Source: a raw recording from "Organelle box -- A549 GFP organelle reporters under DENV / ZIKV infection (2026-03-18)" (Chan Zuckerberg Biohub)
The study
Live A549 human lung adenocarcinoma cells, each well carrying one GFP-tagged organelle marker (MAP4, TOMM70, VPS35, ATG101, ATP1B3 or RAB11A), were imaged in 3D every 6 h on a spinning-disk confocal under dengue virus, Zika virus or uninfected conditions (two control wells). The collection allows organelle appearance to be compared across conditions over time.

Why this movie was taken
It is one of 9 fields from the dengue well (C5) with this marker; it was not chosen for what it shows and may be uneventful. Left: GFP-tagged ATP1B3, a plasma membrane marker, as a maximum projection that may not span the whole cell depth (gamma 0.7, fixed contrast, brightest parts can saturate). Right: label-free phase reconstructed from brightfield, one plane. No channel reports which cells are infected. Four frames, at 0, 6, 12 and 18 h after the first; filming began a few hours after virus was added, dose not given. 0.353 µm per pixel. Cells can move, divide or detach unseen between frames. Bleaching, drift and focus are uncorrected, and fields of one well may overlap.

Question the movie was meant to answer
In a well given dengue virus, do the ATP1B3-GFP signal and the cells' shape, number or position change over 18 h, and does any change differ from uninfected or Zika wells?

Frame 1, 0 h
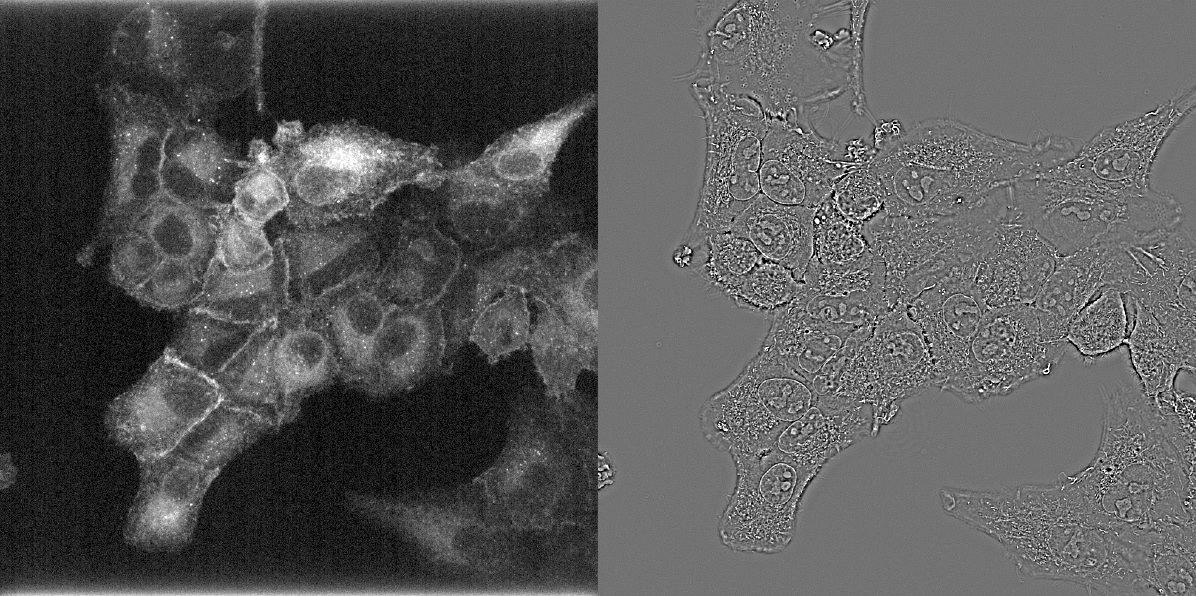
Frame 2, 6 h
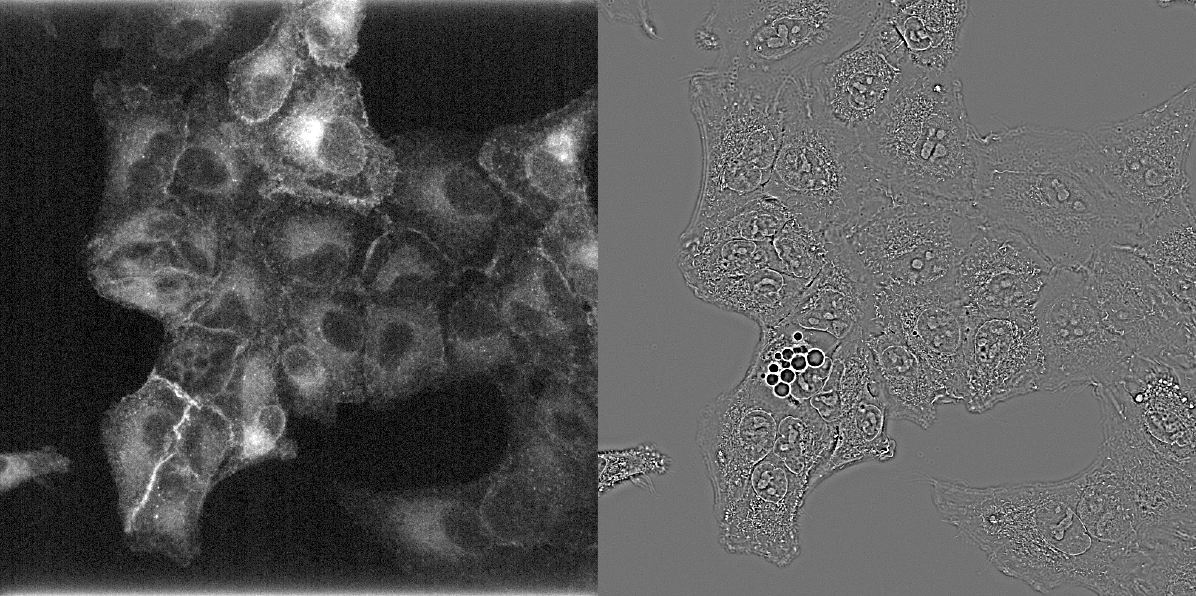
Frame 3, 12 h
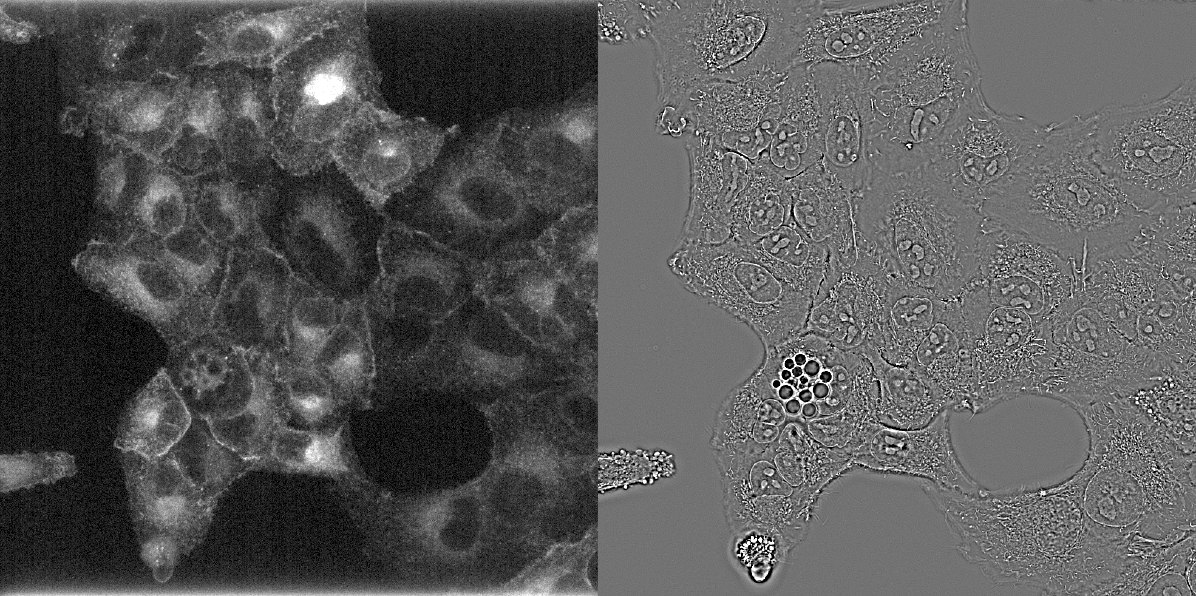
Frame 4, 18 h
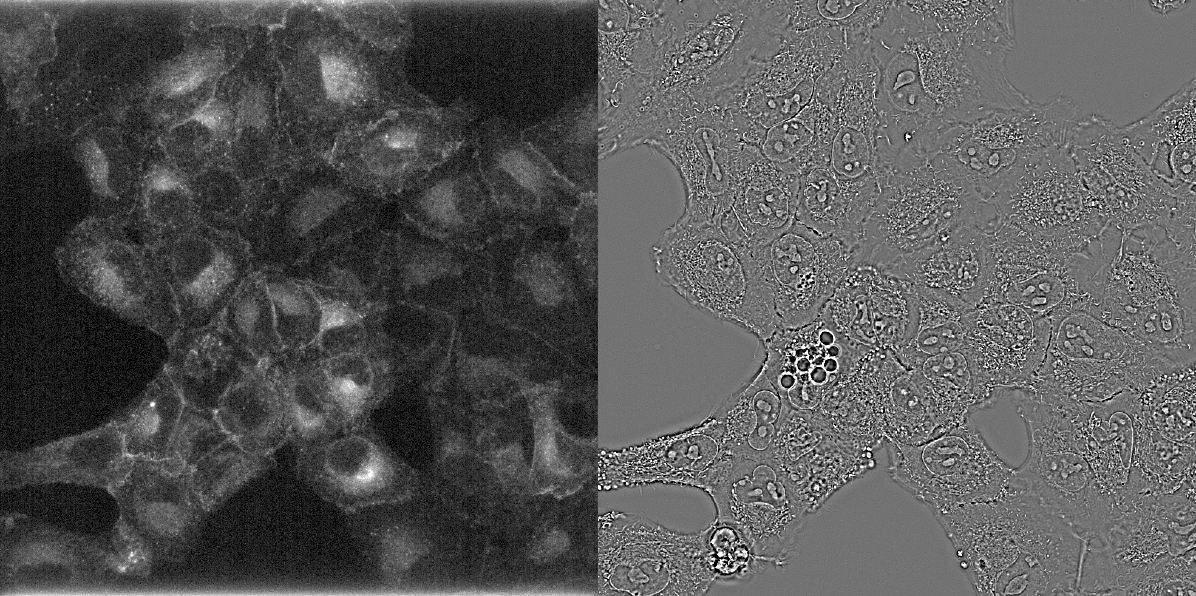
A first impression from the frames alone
Overall ATP1B3-GFP falls while the juxtanuclear pool remains conspicuous. Seen: contacts and flat cytoplasm are dimmer at 18 h while caps still stand out, and the notes record a fall of about 40% in mean signal over cell area. Uninfected fields fell by 0 to 15%, so bleaching alone is unlikely at equal exposure. Inference: the surface-to-internal ratio may be falling through reduced synthesis, blocked ER export, degradation or endocytosis. Less surface pump would matter for ion balance and cell volume. Thinning of spread cells, limited projection depth and focus could contribute.

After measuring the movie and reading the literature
Sodium-pump reporter dims across dengue-exposed cells
In two of two dengue-well fields the glowing sodium-pump subunit ATP1B3 dims by 39% per unit of cell area over 18 hours, against 0% and 15% in two uninfected fields, and the bright patch beside each nucleus dims too, so selective loss from the cell surface is not shown.

Full-stack signal per cell, an infection stain and a second dengue well are needed to tie this dimming to virus, and none is available here.

ATP1B3 is a beta subunit of the sodium pump and helps carry the pump to the cell surface. In this dengue-well field its GFP signal fades steadily. With display gamma undone and background removed, mean signal over cell area falls from 160 to 97 in 18 h, or 39%, matching the first reader's figure; the size is 30-39% across masks. Flat cytoplasm and the brightest pixels dim alike. Juxtanuclear patches remain easy to see but are dimmer too. Contacts look dimmer, but were not measured cleanly.

The mean falls by at least 25% in 4 of 4 virus-well fields (dengue 39% and 39%; overlapping Zika fields 41% and 25%) and in 0 of 2 uninfected fields (0 and 15%). Whole-field totals drop by about a fifth in both dengue fields and rise in both controls, though one Zika total rises 11%. Per nucleus, signal falls 46% and 37% in dengue, against +4% and -28% in controls, so one control overlaps part of the effect. Sideways spreading is a poor explanation in the main movie, where area per nucleus does not increase.

The proposed shift from surface to inside is not shown. In the main movie the periphery loses 41% and the cap 25%, but the per-cell ratio change is not significant (p=0.28). In the second dengue field the cap loses slightly more than the periphery, and the ratio change is again not significant (p=0.15).

I favour a virus-associated loss of the reporter at about 45%. Reduced synthesis is an inferred cause: dengue represses host translation in A549 cells too (PMC5225315). The strongest rival is depth or focus in one well. The maximum projection may omit part of the cell, signal over nuclei falls with the periphery, and percentiles scale almost evenly over the last 6 h. Stable background and edge glow in the main movie argue only weakly against this.

The record has no paper. The nearest known result opened is pump loss in influenza-infected alveolar cells (PMC6121263); beta-subunit ER retention or degradation is known in A549 under high CO2 (PMC7073107, PMC8283768). What is left as new is the ATP1B3 time course in flavivirus wells. Ion balance and volume effects are untested.

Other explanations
1. Projection depth, focus or illumination in well C5 (about 30%). The archive's maximum projection may omit part of the cell and could produce a fall like this; it cannot be tested without the stack. For: near-even scaling from 12 to 18 h; signal over the nucleus falls as much as periphery. Against: in the main movie stable background and edge glow (what the glow tracks is unknown), two fields agreeing, uneven change in boxes on apparently persisting cells (ratios 0.47 to 3.0; matches uncertain, weak).
2. Bleaching alone (under 10%). For: monotonic fall. Against: controls on the same schedule keep 85-100% of their mean; equal exposure is assumed.
3. Spreading (about 10%). Against in the main movie: area per nucleus falls (1006 to 896 square micrometres) while signal per nucleus falls 46%. In DENV_3 area per nucleus rises slightly (1465 to 1533). Height loss cannot be excluded.
4. Changing cell mix (about 10-15%). For: brightness varies strongly between cells; nuclei in frame rise from 23 to 35. One control loses 28% per nucleus while filling in. Against: the whole distribution moves.
5. Selective surface loss or ER retention (about 20%, may coexist). For: periphery -41% against cap -25% in the main movie; ratio falls in uninfected1 (3.81 to 2.71, p=0.0003). Against: ratio rise not significant in 2 of 2 dengue fields (p=0.28, 0.15); p99/p50 flat in the main movie; in DENV_3 cap -44%, periphery -39%. For in DENV_3: p99/p50 rises 4.48 to 6.09.

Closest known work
Nearest: PMC6121263 (opened, passage read): review stating that influenza A lowers Na,K-ATPase in alveolar epithelial cells, including at the plasma membrane. Same: RNA virus, alveolar-type cells, pump falls. Differs: influenza; not ATP1B3-GFP over time. Left as new: the flavivirus-well ATP1B3 time course only.
PMC5225315 (opened, passages read): dengue and Zika repress host translation, dengue also in A549. Same: viruses and, for dengue, cell line. Differs: no ATP1B3 in passages read.
PMC7073107 (opened, passages read): high CO2 retains the beta subunit in the ER and lowers surface pump. Same: A549, protein family. Differs: no virus.
PMC8283768 (opened, passages read): high CO2 drives endocytosis and degradation of the beta subunit; about 30% surface loss. Same: A549. Differs: no virus.
PMC7363852 (opened, passages read): pump inhibitors block Zika. Same: flavivirus and pump. Differs: no pump fall in passages matched.
PMC11274427 (not opened, abstract only): Helicobacter lowers surface pump in gastric cells.

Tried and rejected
Automated cap peaks gave a ratio rise in DENV_7 (2.86 to 3.72), none in DENV_3 (3.00 to 3.04), a rise in ZIKV_3 (2.95 to 4.48) and a fall in ZIKV_8 (4.49 to 4.05); they pick noise maxima in dark cells, so hand-marked nuclei replaced them. The ridge detector's excess over flanks (about 50 everywhere) is its noise floor and is not used. Boxes on cells followed from 12 to 18 h have uncertain matches. Mask threshold 3 changes control ratios (1.35 and 1.27, against 0.89 and 1.08 at threshold 5); dengue falls stay at 30%. Cell-free level is not stable in every movie: it dips to 28 in both Zika fields at 12 h and ranges 34-44 in uninfected2_3. Edge rows in DENV_3, not freed of cells, fall 405 to 368. A check failed (unknown movie). DENV_0, DENV_5 and uninfected1_2 were not opened (limit of five).

